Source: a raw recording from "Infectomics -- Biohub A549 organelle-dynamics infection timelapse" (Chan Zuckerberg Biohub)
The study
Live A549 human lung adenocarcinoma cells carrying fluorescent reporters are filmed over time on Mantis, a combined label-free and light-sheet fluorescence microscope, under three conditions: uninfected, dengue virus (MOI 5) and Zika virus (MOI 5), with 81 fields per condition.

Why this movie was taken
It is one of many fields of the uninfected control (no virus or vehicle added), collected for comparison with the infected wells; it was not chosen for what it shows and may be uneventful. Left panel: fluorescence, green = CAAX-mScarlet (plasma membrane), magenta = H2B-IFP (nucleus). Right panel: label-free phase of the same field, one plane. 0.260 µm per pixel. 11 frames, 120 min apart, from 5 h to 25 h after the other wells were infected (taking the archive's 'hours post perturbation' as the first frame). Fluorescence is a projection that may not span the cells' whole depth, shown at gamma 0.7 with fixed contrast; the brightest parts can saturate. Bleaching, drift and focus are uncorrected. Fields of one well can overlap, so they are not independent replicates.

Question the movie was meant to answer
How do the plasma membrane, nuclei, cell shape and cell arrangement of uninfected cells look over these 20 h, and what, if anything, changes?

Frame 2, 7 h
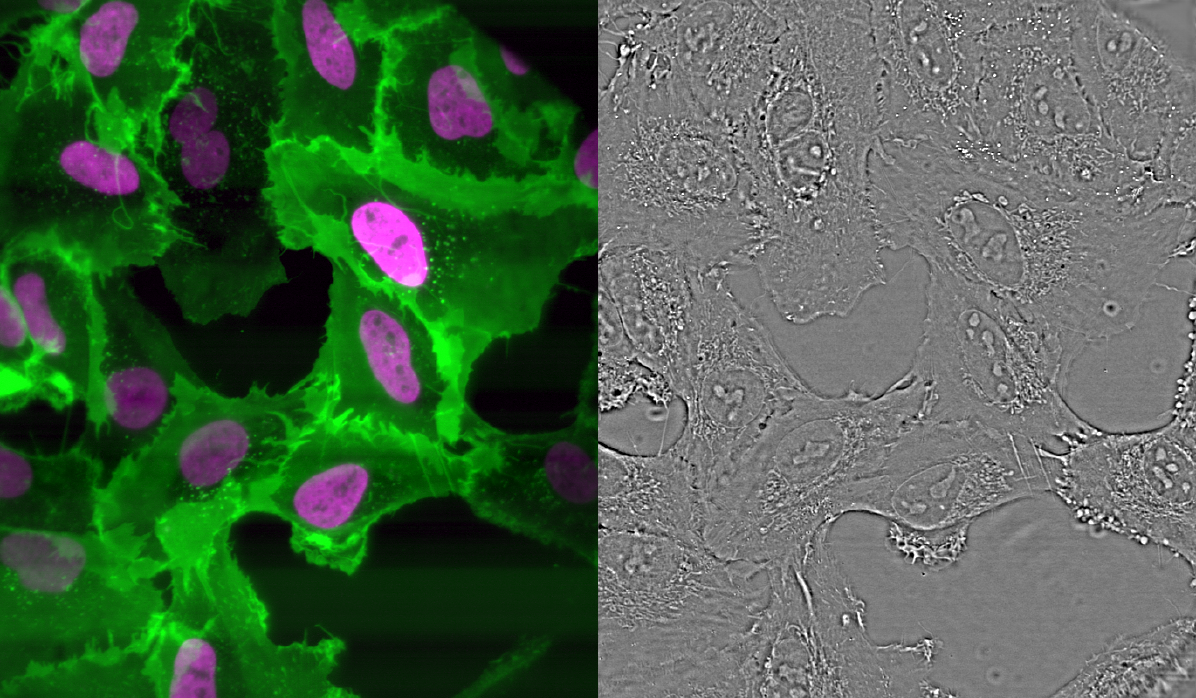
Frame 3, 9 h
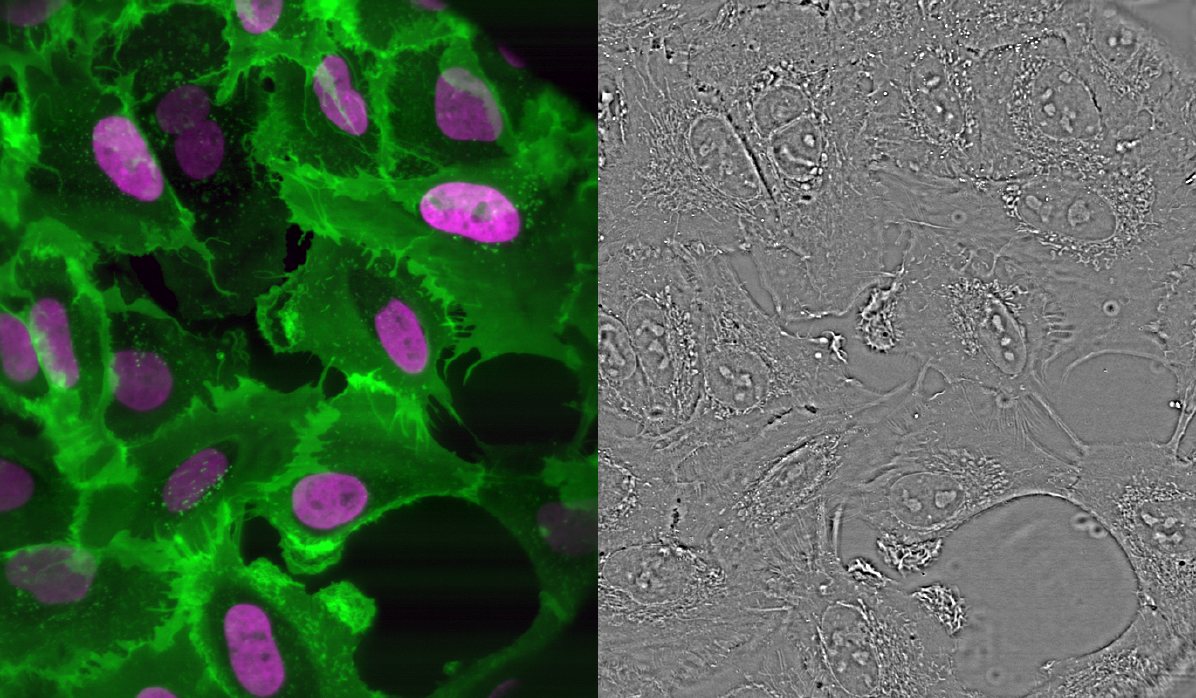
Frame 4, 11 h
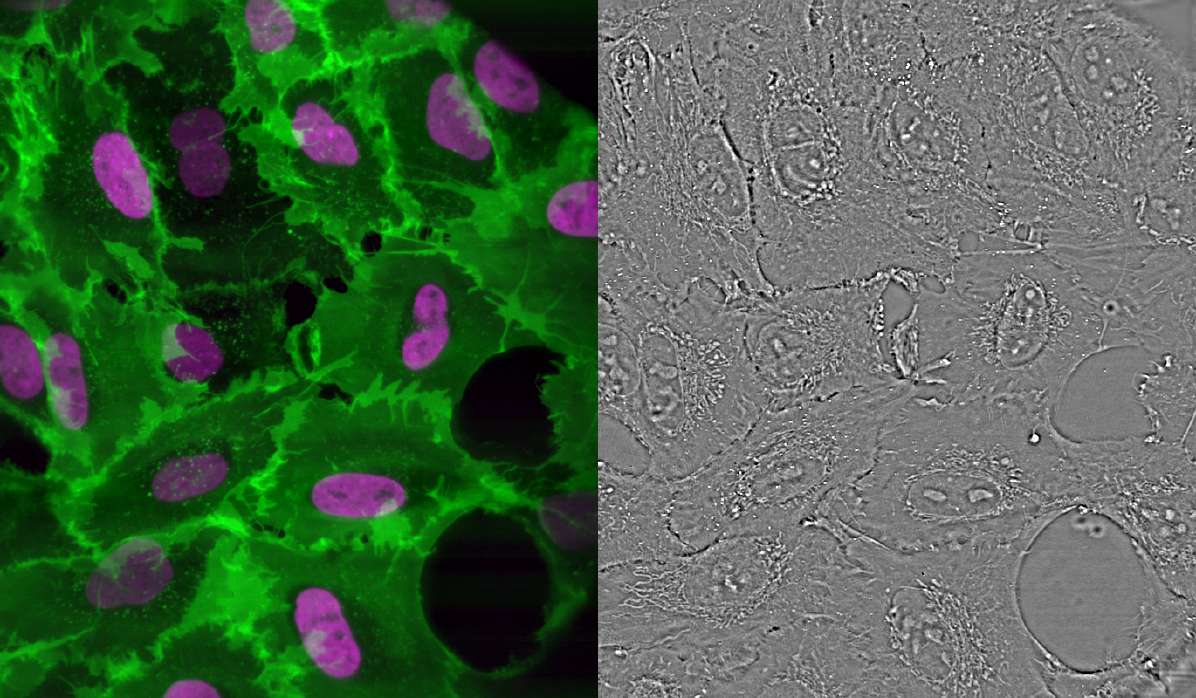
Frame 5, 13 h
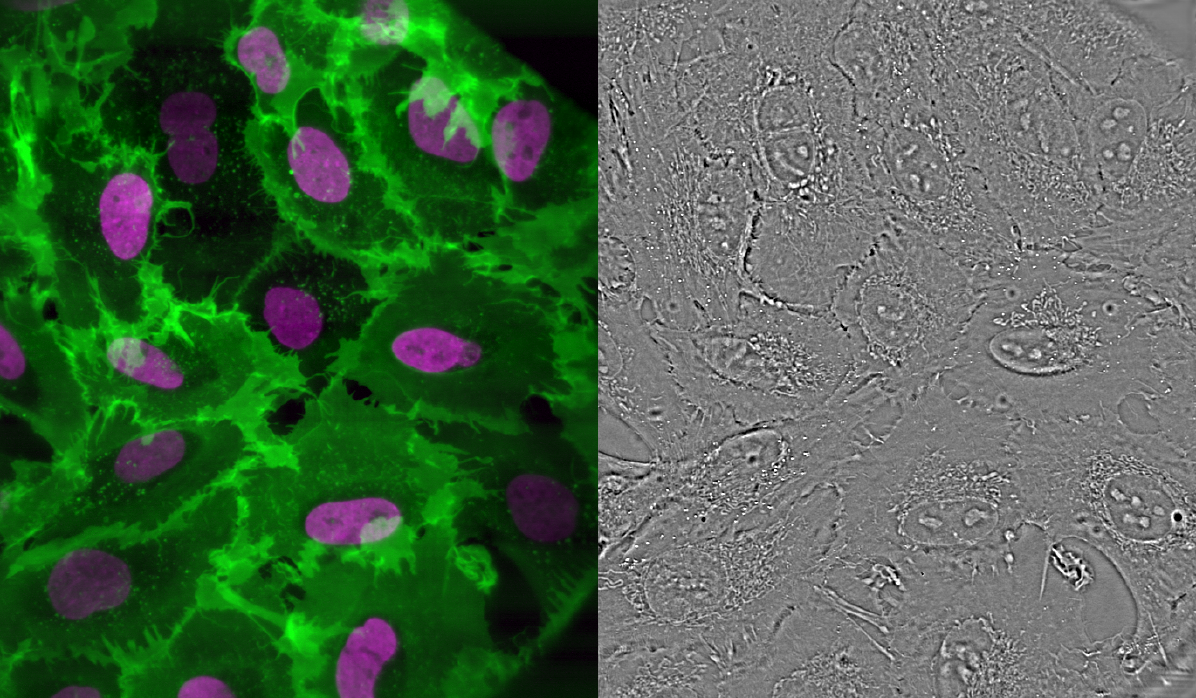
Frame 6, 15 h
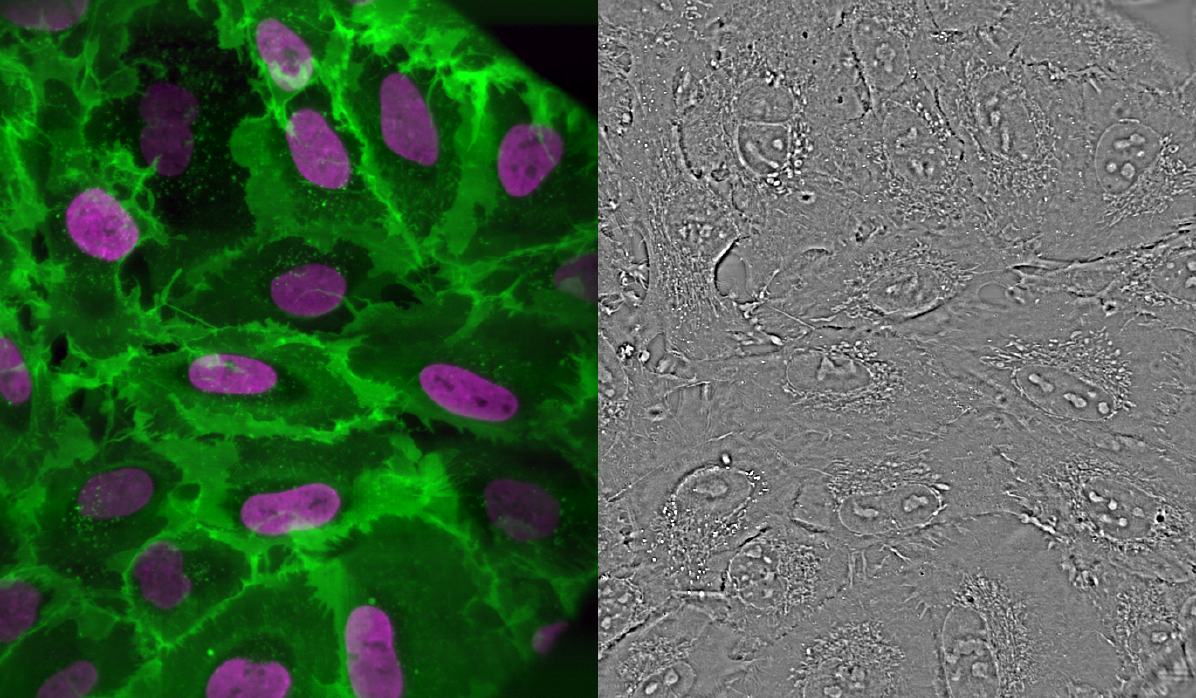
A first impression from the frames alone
An interphase nucleus pinches into two lobes, then bears an H2B-poor knob, then recovers on an open substrate. Seen: the same nucleus is oval at 9 h, two-lobed with a narrow neck at 11 h, oval with a small H2B-poor knob at 13 h and smooth at 15 h. There is no chromatin condensation and no second nucleus. At 9 to 11 h its cell has a narrowing tail, and taut strands tether it toward the right gap. Known: squeezing through narrow pores can cause nuclear constriction, blebbing and envelope rupture. Inference: cytoskeletal pulling or overlapping neighbours may constrict the nucleus without any imposed channel, and the knob may be a healed bleb or herniation.

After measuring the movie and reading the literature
A nucleus briefly pinches, then smooths again
In uninfected lung cancer cells on an open surface, one non-dividing nucleus (a single case) was two-lobed, two hours later carried a small dim knob, and two hours after that was smooth; this fits ordinary reversible nuclear reshaping or a short-lived nuclear bleb, and its cause was not tested.

A single interphase nucleus in the uninfected control changes shape as the first reader said: two lobes with a neck at 11 h, an oval with a dim knob at 13 h, smooth at 15 h. This is one event in one cell. Another movie of the same well, 004001, overlaps this field and shows the same neck and knob (H2B match 0.98-0.99), so a bad scan, compression or splicing did not make them. The fluorescence is a projection, however, and two scans share that limit: depth could still alter how deep the notch or how dim the knob looks.

Some details change. The 9 h nucleus already has a scalloped end and the 7 h one a shallow waist. Strands are visible at 9 h but not clearly on this cell at 11 h. The nucleus is bent again at 21 h, so 15 h is a pause in continuing reshaping.

Projected area shrinks by a quarter and recovers in both scans. That suggests rounding and re-flattening, but summed H2B is flat from 9 h in one scan and rises about 50% in the other, so this is not proven. I had also thought the knob might be tilted out of the imaged depth. A focus test went against that: its edge is as sharp as the body's in both scans. The notch at 11 h, in contrast, is a gradual ramp, consistent with a thin or sloping surface.

No neighbour edge crosses the neck. Organelle clusters appear to flank it, but the texture measure could not show that they overlie the knob. Nucleolus order suggests that the upper lobe becomes the knob. I favour, at about even odds, reshaping of a soft nucleus with one thinned pole.

A true bleb is a close rival, at 38%. The knob has 0.44-0.53 of the body's H2B, against 0.58 in HT1080 blebs, and some blebs are reabsorbed within hours. Only lamin, NLS and z-stack data would decide. Rupture, healing and the force responsible are untested.

Lobed or budded nuclei are common in three of the four other non-overlapping movies, so a lobed shape alone is ordinary. The exact sequence was not found in a second cell, and my tracking was too fragmented for a rate. One field per virus says nothing about infection.

The record has no paper. Nuclear shaping during migration, H2B-poor blebs, their reabsorption and nuclear rupture in A549 after contractility is raised are in print. What remains is one documented case of a known kind.

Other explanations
Nuclear bleb or herniation, about 38% (raised after the focus test). For: discrete, in-focus 5 µm knob, H2B ratio 0.44-0.53 in two scans, close to 0.58 for H2B-mCherry blebs in HT1080; about half of MEF blebs are reabsorbed in interphase and secondary ones last 1-1.5 h. Against: a nucleolus-like hole and apparent descent from a whole lobe; HT1080 blebs average 13.1 h and most last to mitosis. Rupture and healing are untested. 
Knob tilted out of the imaged depth, about 5%. For: ends vary in brightness between scans. Against: sharp knob edge. 
Squeezing by an overlapping neighbour, about 4%. For: neighbours ride over this nucleus at 17-25 h. Against: no CAAX brightening at the waist at 11 h (0.096; lobes 0.095, 0.111). 
Two nuclei, binucleation or division, about 2%. Against: continuous chromatin across the neck, one nucleus before and after, no condensation. 
Scan, compression or display artefact, about 1%. Against: same shapes in an overlapping scan.

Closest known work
Nearest: PMC13761373 (opened by keyword): life histories of nuclear blebs in MEF and HT1080; about half of MEF blebs reabsorb in interphase, reabsorbed secondary ones last 1-1.5 h, HT1080 blebs average 13.1 h. Same: reversible protrusion without an imposed channel. Differs: NLS reporter, other cells. What is left as new: one A549 nucleus in which a two-lobed stage precedes an H2B-poor knob. 
PMC8730821 (opened by keyword): nuclear shape follows moving cell boundaries and excess lamina area allows it. Same: reshaping over migration time. Differs: no pinch-knob sequence in the passages read. 
PMC13750403 (opened by keyword): H2B-mCherry bleb-to-body ratio 0.58 in HT1080, with NLS-GFP controlling for volume, which is lacking here. 
PMC11883270 (opened by keyword): DNA density in blebs about half the body. 
PMC5527285 (opened by keyword): raised contractility ruptures nuclei in A549 and other cancer cells; needs PPP1R12A or PPP1CB depletion. 
PMC10308086 (not opened, title/abstract only): nuclear shapes from excess lamina area.

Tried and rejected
Knob tilted out of focus: went against it, edge as sharp as the body in both scans. Conserved summed H2B: held in main from 9 h, failed in 004001 (+50% from 9 to 15 h) and at 7-9 h in both. Phase-texture test for organelles over the knob: inconclusive. Herniation at 9 h: the CAAX-dark zone beyond the H2B edge is filled with organelles in phase. Rates of knobs: first screen missed the 11 h waist; second caught both frames but its tracks are fragmented and its printout was cut. An earlier statement that 006003 had no lobed nuclei was wrong. The bottom montage row of a check mixes positions and was not used as a track. A check plotting error rerun as a check. Area at 23 h merges with a neighbour and is ignored.

